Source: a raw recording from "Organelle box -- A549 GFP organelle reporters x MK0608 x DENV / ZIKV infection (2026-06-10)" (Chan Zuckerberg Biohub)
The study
Live A549 human lung adenocarcinoma cells carrying a GFP organelle marker and an mCherry virus reporter are filmed with or without dengue or Zika virus, and with MK-0608 (a chemical inhibitor of viral genome replication) or its solvent DMSO.

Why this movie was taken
It is one of many fields in a condition-by-marker collection, not chosen for what it shows. These cells are uninfected and given 30 µM MK-0608; companion movies show uninfected cells with DMSO and dengue-infected cells with either treatment. Top left: GFP-G3BP1, a stress granule marker (maximum projection, which may not span the full cell depth). Top right: label-free phase, one plane. Bottom left: mCherry pAL40, a dengue infection sensor; from general knowledge, such sensors are anchored in the endoplasmic reticulum and move into the nucleus when cut by the viral protease. Bottom right: merge, GFP green, mCherry magenta. Spinning-disk confocal, 0.352 µm per pixel, four frames at 0, 6, 12 and 18 h after the first. Display gamma 0.7, fixed contrast; bright parts can saturate. Bleaching, drift and focus are uncorrected. Cells can move, divide or detach unseen between frames.

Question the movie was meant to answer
In uninfected cells given the drug, how are G3BP1 and the sensor distributed, and does either, or the cell layer, change over 18 h?

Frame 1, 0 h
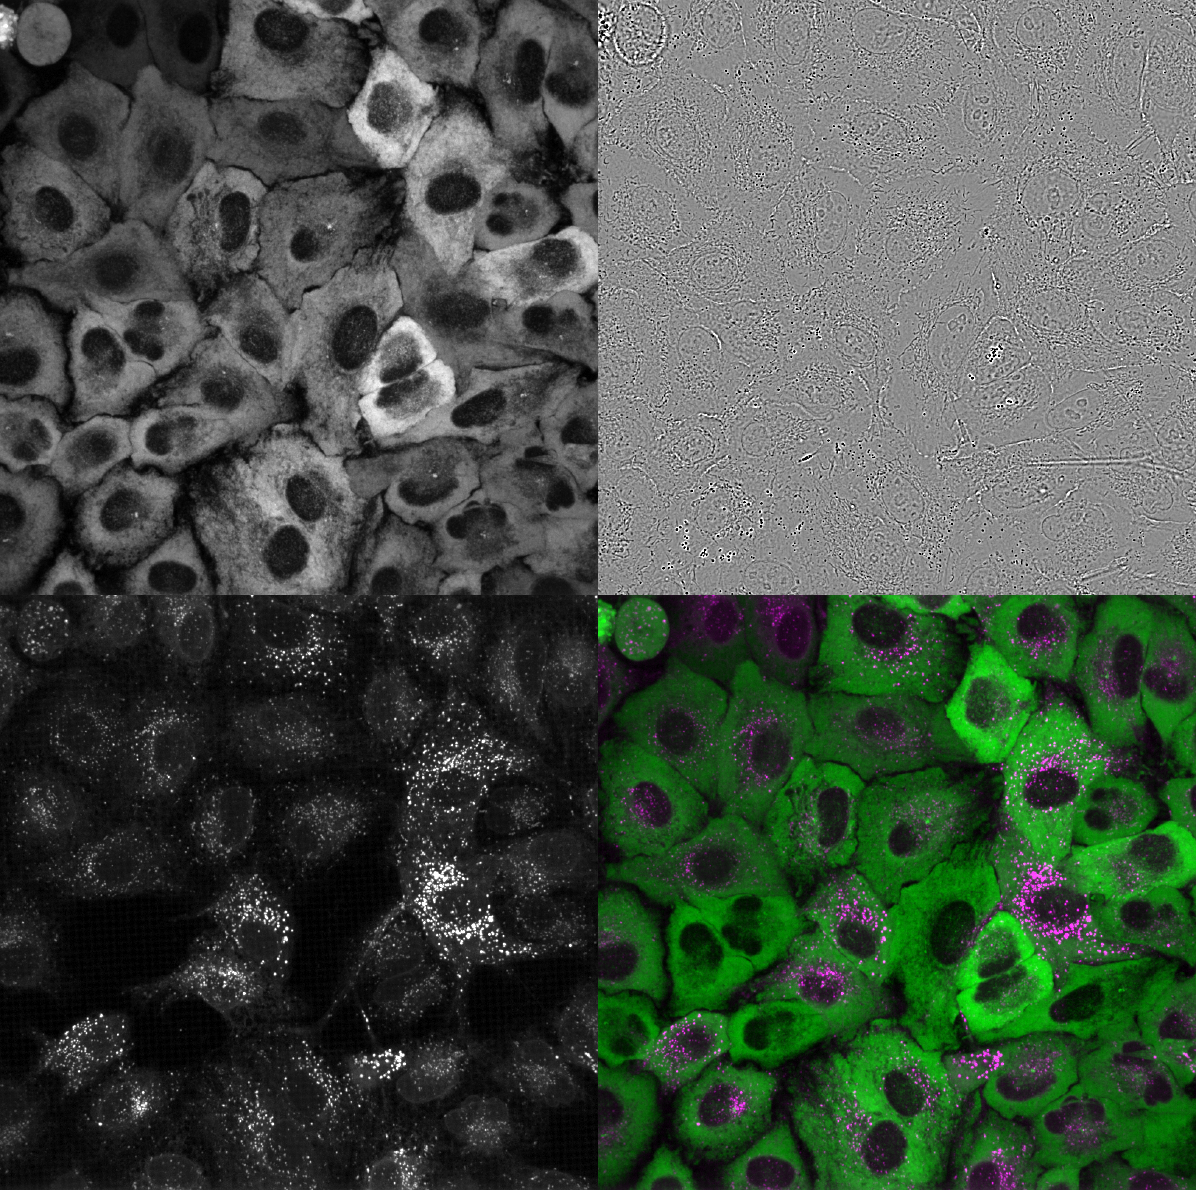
These A549 lung carcinoma cells form a nearly confluent epithelial-like sheet, and each reporter watches for a different disturbance. G3BP1 is an RNA-binding protein that normally stays dispersed in the cytoplasm. When translation initiation stalls, it condenses with released mRNAs into stress granules. The pAL40 sensor should stay tethered to the ER unless dengue protease cuts it and sends mCherry to the nucleus. MK-0608 is a nucleoside analogue aimed at the viral polymerase, so without virus this field tests whether the drug itself stresses the cells or alters the sensor.

At this first time point the cells look largely unstressed: G3BP1 fills the cytoplasm smoothly and leaves nuclei dark, with only a few small perinuclear specks, too sparse for a typical stress granule response. Its level differs severalfold between neighbours, probably from unequal expression. The sensor is also uneven, nearly absent in some cells. A dim haze that brightens along nuclear rims fits ER and nuclear envelope, but most of the bright signal is in puncta. These may be lysosomes, where mCherry is known to stay fluorescent (PMC3931630), but no organelle marker confirms that. No nucleus is strongly filled, as expected without protease. Several cells have lobed or multiple nuclei, suggesting earlier faulty divisions. One round cell, about 19 µm across, has G3BP1 throughout and no nuclear shadow, so it is probably in mitosis. The granular, G3BP1-bright body against it may be a dying cell or its remains.

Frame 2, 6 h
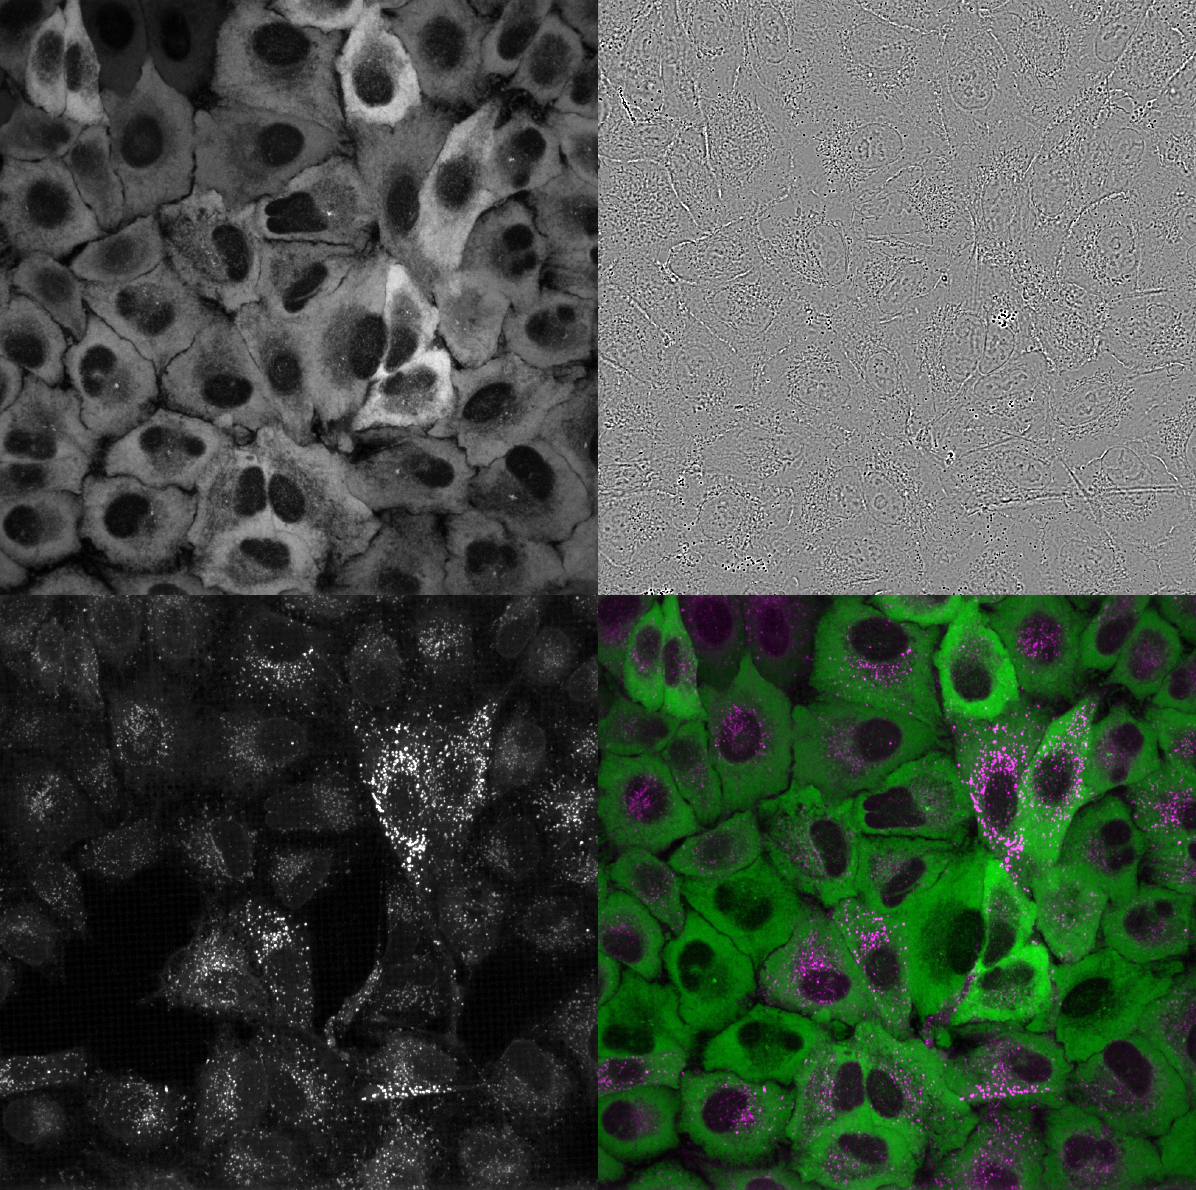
The sheet keeps remodelling and dividing, with no sign of a translational stress response after six more hours in MK-0608. Where the round cell without a nuclear shadow sat, two narrow cells with nuclei now lie side by side. They are up to about twice as bright in G3BP1 as that cell, and far brighter than its dim neighbours. Division would explain this, because G3BP1 that had spread through the whole mitotic cell is again shut out of new nuclei. Cytokinesis itself fell between frames. Beside the G3BP1-brightest pair, another cell has lost its nuclear shadow: G3BP1 fills it and small dark slits mark its centre in the sensor signal. It is probably in mitosis, its chromosomes excluding both reporters. The large region that showed two nuclei now has three. A seam runs between two facing nuclei, and the third lies in a cell with its own border, so these are separate cells; a division or a neighbour moving in could have added one.

The cells also exchange neighbours. The cell richest in sensor puncta appears to have moved past its G3BP1-brighter neighbour, and the bright pair has become more elongated and partly separated. Such motility probably reflects actin-driven crawling with remodelling of junctions.

G3BP1 remains diffuse, with the same sparse perinuclear specks. The sensor stays in cytoplasmic puncta and a dim haze and the nuclei remain unfilled, so neither continued drug exposure nor growth detectably mimics protease cleavage.

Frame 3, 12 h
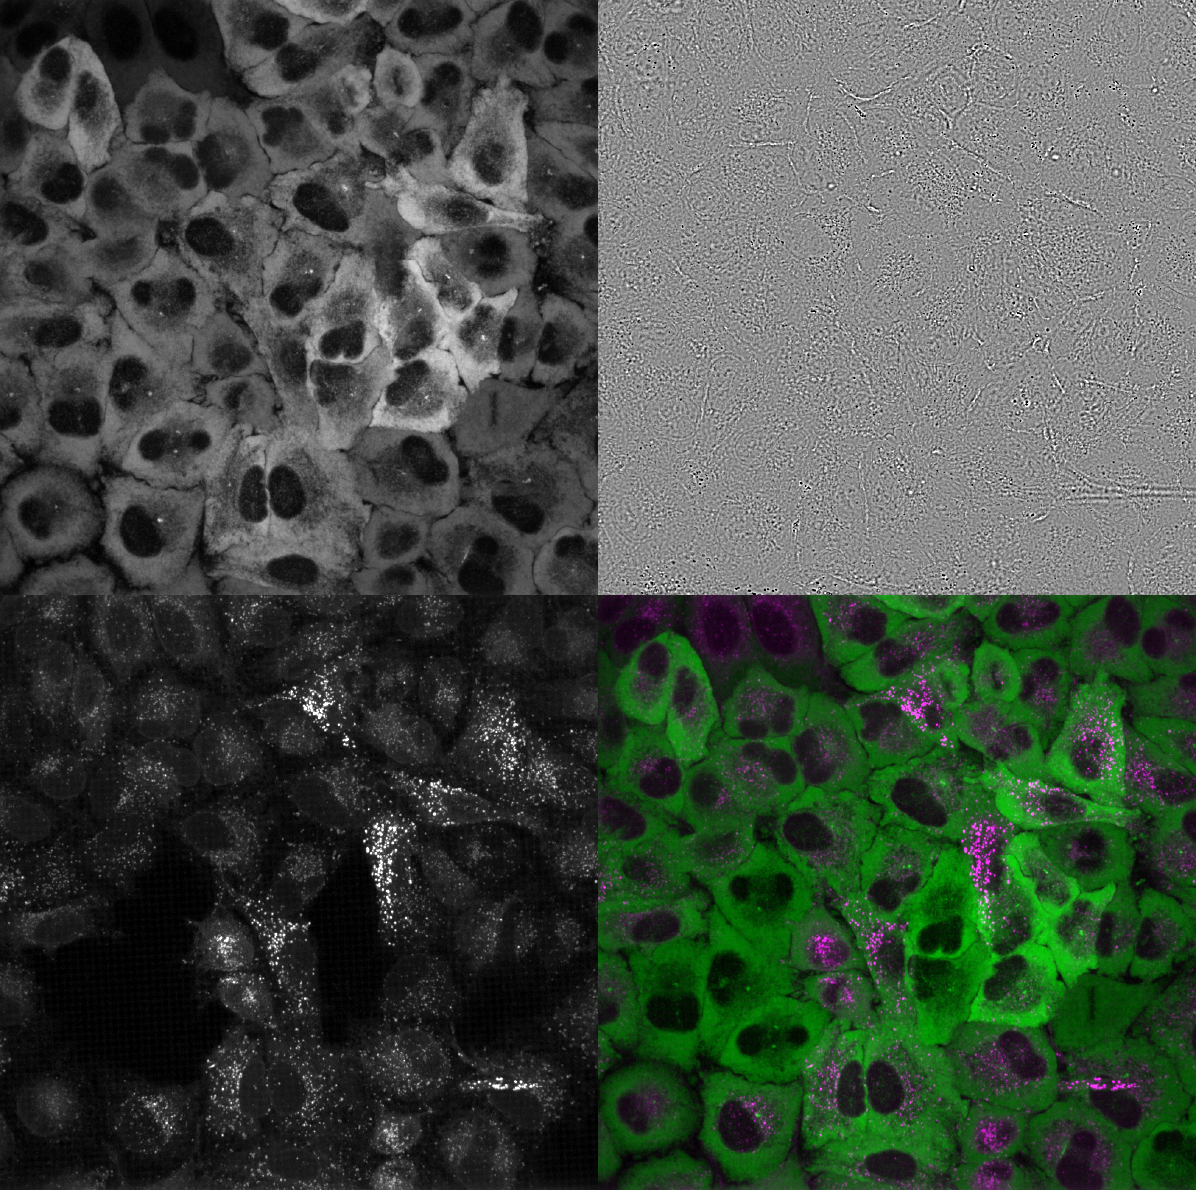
The sheet is proliferating under MK-0608, now with two clear stages of mitosis in one frame. Below the G3BP1-brightest group, a cell without sensor signal has lost its round dark nucleus. G3BP1 fills it around a thin dark bar about 11 µm long, most likely a metaphase plate seen edge-on after the nuclear envelope broke down. Near the upper edge, where one G3BP1-bright cell with a single nucleus lay at 6 h, two small rounded bright cells now sit with a cleft between them. Each holds a narrow dark bar, roughly parallel to the other and about 17 µm away. These are most likely sister cells in telophase, with chromosomes still compact and cytokinesis nearly or fully done.

Other divisions are inferred from inherited reporter levels. The large sensor-negative cell has probably become two sensor-negative cells, and a nearby puncta-rich cell two small ones that both carry puncta. That is how cytoplasmic vesicles would be shared out at cytokinesis. The cell without a nuclear shadow at 6 h is gone, and two G3BP1-bright cells with similar sensor haze near its place may be its daughters. Cells are now smaller and more crowded, so the drug has not blocked the cell cycle.

G3BP1 remains diffuse with sparse specks, and no nucleus fills strongly with sensor.

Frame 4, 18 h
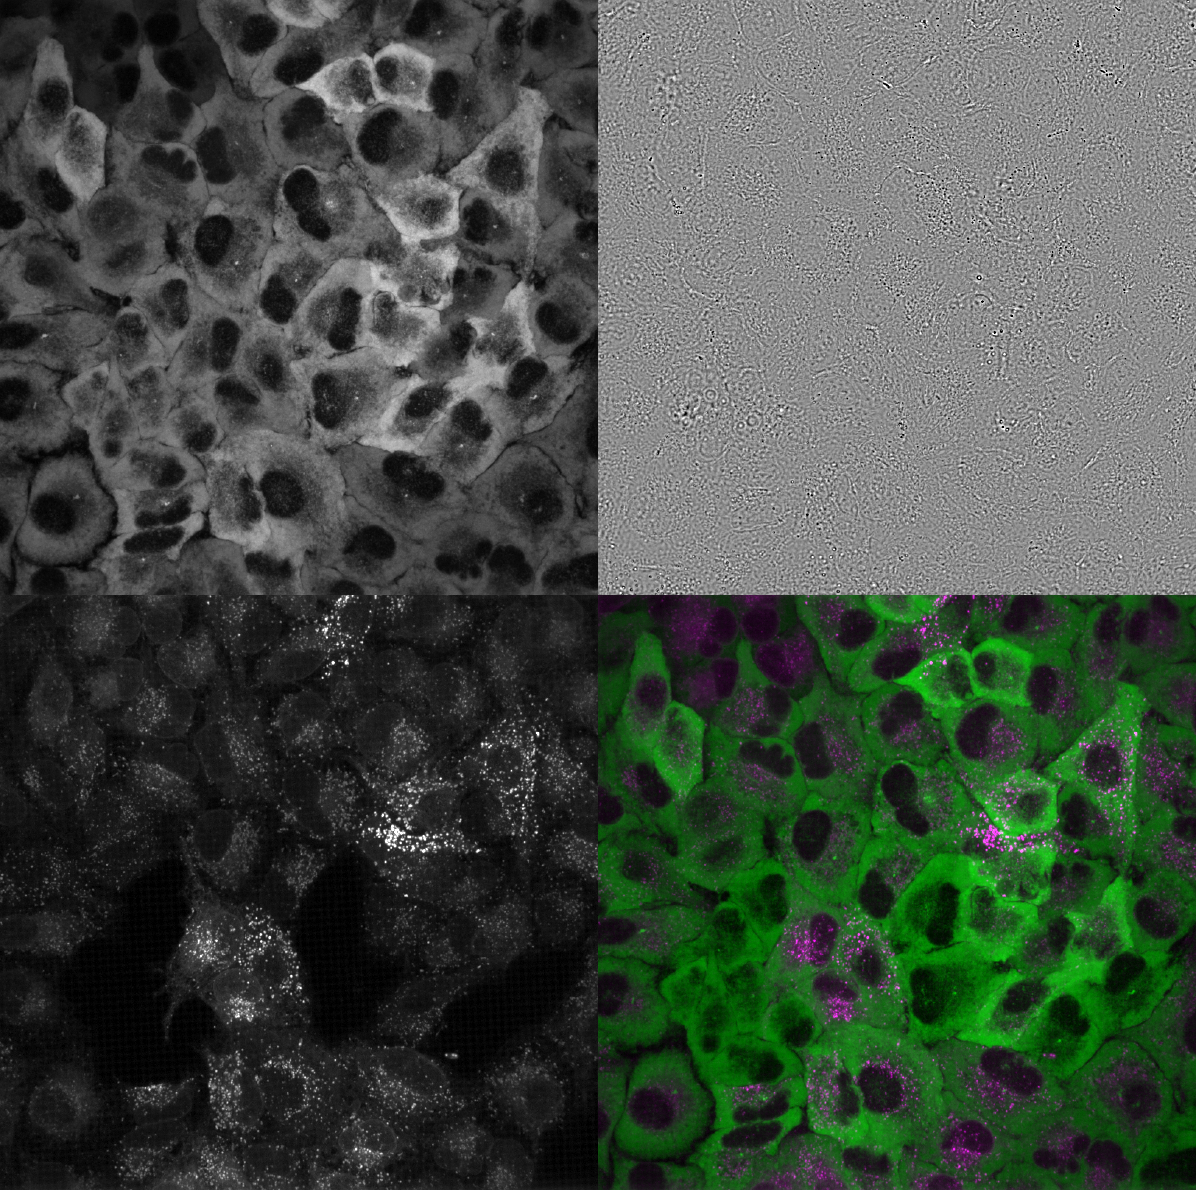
The cells have gone on through mitosis and kept crowding in. Near the upper edge, the two telophase sisters have stayed side by side, spread out and rebuilt nuclei: each bar has been replaced by an interphase nucleus, with G3BP1 still high in both. Their division has therefore run to completion in the drug. At lower left, a cell with one large nucleus appears replaced by two flattened cells with parallel facing nuclei, as expected soon after cytokinesis. The metaphase plate is gone, but its daughters cannot be identified among neighbours that have rearranged. The small puncta-carrying cells have enlarged and flattened, consistent with daughters re-spreading, while the sensor-negative cells to their left are now several smaller ones, so division probably continued there too.

G3BP1 remains diffuse with sparse specks, no more numerous than at the start. Sensor puncta stay mainly cytoplasmic without strongly filled nuclei. The faint smooth signal over nuclei is about as strong as the haze around them, so it gives no sign of release into the nucleus; it may be ER above and below them. Over 18 h, MK-0608 produces no visible stress granule response or protease-like sensor shift. Lobed nuclei persist, but they were present at the start and are also common in uninfected cells given DMSO, so the drug need not have caused them.

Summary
A549 cells maintain a living sheet by crawling, exchanging neighbours and dividing, while two reporters watch for separate disturbances. G3BP1 would condense into stress granules if translation initiation stalled; the ER-tethered sensor should send mCherry to the nucleus only if viral protease cuts it. At 0 h G3BP1 is diffuse with sparse perinuclear specks, and the sensor lies in bright cytoplasmic puncta over a dim ER-like haze, with large differences between cells. A round cell without a nuclear shadow has become a pair by 6 h, when another cell has lost its nuclear shadow, probably in mitosis. At 12 h one cell shows a probable metaphase plate and, near the upper edge, two sister cells are probably in telophase. By 18 h those sisters have spread and rebuilt nuclei, and two facing nuclei occupy what seemed one cell at lower left. Divisions between frames are inferred from shape and reporter levels. The sheet ends more crowded, with both reporters in broadly their starting arrangement.

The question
The movie largely answers it. In all four frames G3BP1 is diffuse and cytoplasmic; bright specks number 58 at 0 h and 59 at 18 h. The sensor over nuclei stays at 0.8 to 0.9 of the level around them. The same measures do detect a response in a companion field with dengue and DMSO, where specks rise from 67 to 402 and the typical nuclear ratio from about 0.9 to 11. The layer does change: cells rearrange, more and smaller cells crowd the field, and mitotic figures at 6 and 12 h, with sisters respreading by 18 h, show division under MK-0608. Two uninfected DMSO fields also crowd, keep sparse specks and do not fill their nuclei, so no gross drug effect appears, though a few fields cannot exclude a small one. A granular body at 0 h may be a dying cell; I see no widespread death or detachment. Transient granules could be missed between frames. The brightest puncta dim here and in DMSO fields alike, so intensity trends without bleaching correction say little about the drug.

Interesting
First, sensor-poor cells occupy persistent patches that still express G3BP1, from 0 to 18 h, and one such cell is in metaphase at 12 h. They may be clones that silenced or never received the sensor. In the dengue field with DMSO, a cell in such a patch forms G3BP1 granules at 12 h while its nucleus stays dark for sensor, so these patches may hide infection. I am confident of the patches, less so of clonality. Single-cell sorting, regrowth and reporter DNA and RNA measurements, with viral antigen staining of the patches, would test it.

Second, sensor puncta and the dim haze with nuclear rims look like two pools. In the dengue field the haze disappears as nuclei fill, yet more than half the puncta remain at 18 h, so the haze is probably the cleavable ER pool and the puncta largely are not. They may be lysosomes retaining mCherry, or sensor aggregates; I am moderately confident they are not simply ER. Lysosome and ER co-labelling, with a pulse-labelled sensor, would distinguish these.

Third, many cells have lobed or notched nuclei, some with a G3BP1 speck beside the notch, for example at 6 and 12 h. Lobed nuclei are common with DMSO too, so the drug need not cause them. The notch may hold the centrosome, with specks being aggregates or small condensates collected there. The shapes are clear, but this link is a guess. Pericentrin and stress granule RNA staining, with nocodazole and DMSO controls, would test it.

